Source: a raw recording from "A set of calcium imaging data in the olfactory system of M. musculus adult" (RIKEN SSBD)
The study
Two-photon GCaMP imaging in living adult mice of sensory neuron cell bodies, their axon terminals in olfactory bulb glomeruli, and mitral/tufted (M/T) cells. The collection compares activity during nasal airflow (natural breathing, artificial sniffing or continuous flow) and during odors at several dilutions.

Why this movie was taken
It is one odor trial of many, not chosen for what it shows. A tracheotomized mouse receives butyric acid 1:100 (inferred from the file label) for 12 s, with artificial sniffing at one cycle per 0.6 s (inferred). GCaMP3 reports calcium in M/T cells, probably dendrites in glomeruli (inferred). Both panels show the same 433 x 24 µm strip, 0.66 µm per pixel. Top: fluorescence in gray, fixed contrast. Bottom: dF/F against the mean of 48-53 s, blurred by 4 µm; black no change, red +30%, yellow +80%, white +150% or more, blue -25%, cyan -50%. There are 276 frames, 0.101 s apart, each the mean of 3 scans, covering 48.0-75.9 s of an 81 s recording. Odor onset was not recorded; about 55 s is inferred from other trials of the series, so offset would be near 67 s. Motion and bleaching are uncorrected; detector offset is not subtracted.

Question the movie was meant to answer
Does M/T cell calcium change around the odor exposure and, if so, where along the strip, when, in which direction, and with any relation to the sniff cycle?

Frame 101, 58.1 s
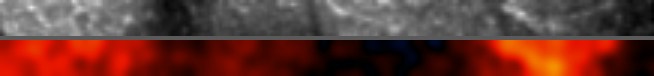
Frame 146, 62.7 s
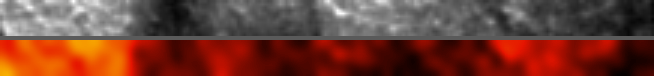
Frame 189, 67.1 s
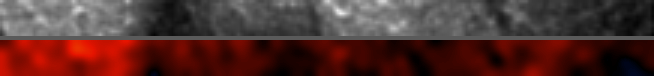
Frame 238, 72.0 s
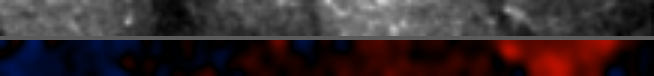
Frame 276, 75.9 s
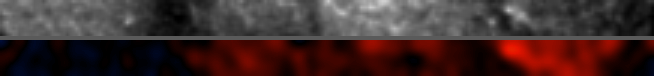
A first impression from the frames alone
The leftmost tufts drop about 5% below baseline and lose their sniff ripple while the other strongly driven glomerulus rebounds. Seen: the leftmost patch is mostly below baseline from 67.9 to 75.1 s and close to baseline at 75.9 s, and the far-right patch rises over the same seconds. By the notes, the ripple is absent near 72 s and back to about its pre-odor size at the end. Two glomeruli driven in similar ways by one odor thus have opposite aftereffects. Inference: loss of both mean signal and ripple suggests reduced tonic drive or lingering inhibition rather than a pure offset. One caution is that the left end of this patch already shows some below-baseline areas at 53.0-55.0 s, so slow bleaching or drift may supply part of the deficit.

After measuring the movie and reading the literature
One glomerulus goes quiet after an odor ends
In 4 of 4 repeats in what appears to be one mouse, one strongly activated patch of the olfactory bulb sat slightly below its resting level after a 12-second odor and nearly stopped pulsing with each artificial sniff for about three seconds, while a neighbouring patch kept pulsing.

When butyric acid ends, the left glomerulus does not simply return to rest. In 4 of 4 trials of this field, apparently from one mouse, its fluorescence falls below the pre-odor level within about a second and its sniff-by-sniff pulse nearly vanishes for about three seconds. No cause could be tested: there is no sensory-terminal signal, drug, blank trial or second color.

The drop is 5-6% on the color scale and 9-12% on the gray panel, whose black level inflates percentages; no pre-odor 2 s mean is lower than -2.2%. The ripple at 68.4-70.8 s is 0.3-1.2%, below every pre-odor window of that length in each trial, though slightly above off-frequency noise in 3 of 4, so a trace may remain. The middle patch, measured identically, keeps its ripple (7.5-7.9% before, 9.4% after), so airflow continued and frame averaging did not erase the rhythm.

Sideways motion is below 0.1 um. Pre-odor trends have mixed signs; in two trials, including the main one, drift could supply up to about a third of the drop. It would not explain the climb back. Focus and blood-flow changes are not excluded.

Two parts of the first reading need changing. First, the right glomerulus is not opposite from the start: it too dips, by 4-16% at 67.9-68.7 s in 4 of 4, before rising to +42 to +57%. Second, drop and ripple loss do not share one recovery. By 74.1-75.9 s the ripple is 73-110% restored while about half the drop remains (4 of 4).

What might cause it? Sniffing should sustain roughly 5-13% of the resting signal, judged from the pre-odor ripple and decay constant, so losing that drive could produce the early drop. Silenced sensory neurons are my leading guess, at 40%. Two results go against a simple version: the lasting drop with ripple restored, and the fact that the left patch fades less during odor than the right (93-103 to 74-77%, against 153-182 to 62-72%) yet stays low longer. Inhibition within the bulb (30%) and an intrinsic calcium undershoot (25%) remain open. Imaging the sensory terminals of this glomerulus would separate the first from the others.

The source paper could not be read; the label hints that these trials may be plotted there. The nearest paper opened, PMC8059884, shows M/T suppression together with reduced glutamate; peripheral habituation lasting minutes is shown in PMC4585128. What I did not find is seconds-long loss of sniff ripple after odor in one glomerulus, but ten searches of one archive are a weak negative. I score it as a repeatable, modest new case of a known kind.

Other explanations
1. Lingering inhibition within the bulb or from cortex (about 30%). For: confined to the glomerulus; duration not predicted by fade during odor; a lasting drop with ripple back fits a tonic component. Against: no direct evidence; not required by the size of the early drop. Untested.
2. Intrinsic after-hyperpolarization or calcium undershoot of M/T cells, with GCaMP3 insensitive at low calcium (about 25%). For: drop outlasts ripple loss; GCaMP3 is insensitive at low calcium (established knowledge). Against: ripple is nearly restored while the mean is still low, so low fluorescence alone does not hide it; the right patch had the larger response and recovers in 1-2 s. Untested.
3. Bleaching, drift, motion or focus (about 4%). Against: recovery upwards, mixed pre-odor trends, small lateral shift, 4 of 4, ripple kept beside it. For: trend of the right sign in 2 of 4. Axial focus and haemodynamics not excluded without a reference channel.
4. Sniffing stopped (about 1%). Against: middle patch pulses throughout, 4 of 4.

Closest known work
Nearest opened: PMC8059884 (passages), glutamate and calcium imaging on M/T dendrites. Same: M/T calcium suppression, nearly always with reduced glutamate input, possible causes given as adaptation, receptor inhibition or external tufted cells. Differs: suppression window ends 0.5 s after odor; no sniff-ripple loss after odor in the passages read. What is left as new: seconds-long loss of sniff ripple after odor in one glomerulus, with the mean recovering later than the ripple.
PMC4585128 (passages): 30 s odor reduces later glomerular odor responses for minutes, attributed to sensory-neuron adaptation. Differs: tests odor responses, not rest or ripple.
PMC7378796 (passages): sniff-locking of sensory and output neurons. Differs: no odor aftereffect in passages read.
PMC3610170 (passages): sniff-triggered glomerular signals, habituation during odor. PMC8127944 (passages): plume tracking, excludes offset dynamics.
PMC6397952 (search opening only): M/T cells selective for concentration decreases; relates to the right-patch rebound.
Patterson et al. 2013 on odor afterimages: lead from memory and a citation; not found or opened.

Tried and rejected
Motion, saturation, repeated frames and general sniff failure. Drift: rejected as full cause, not as part of it in 2 of 4 trials. Black point: changes size, not sign. Excerpting and averaging: the 48-53 s reference is short, but no pre-odor 2 s mean falls below -2.2%; 0.101 s frames of 3 scans sample a 0.6 s cycle about six times and the same averaging preserves the middle patch's ripple. Fits ending before about 68.5 s are affected by the odor decay. The cut at 75.9 s hides full recovery. The dark gap (x 155-185) was not used as a control because it brightens with the left patch. Rejected: "opposite aftereffects" in simple form, since both driven patches dip first (4 of 4), and my earlier statement that mean and ripple recover together.

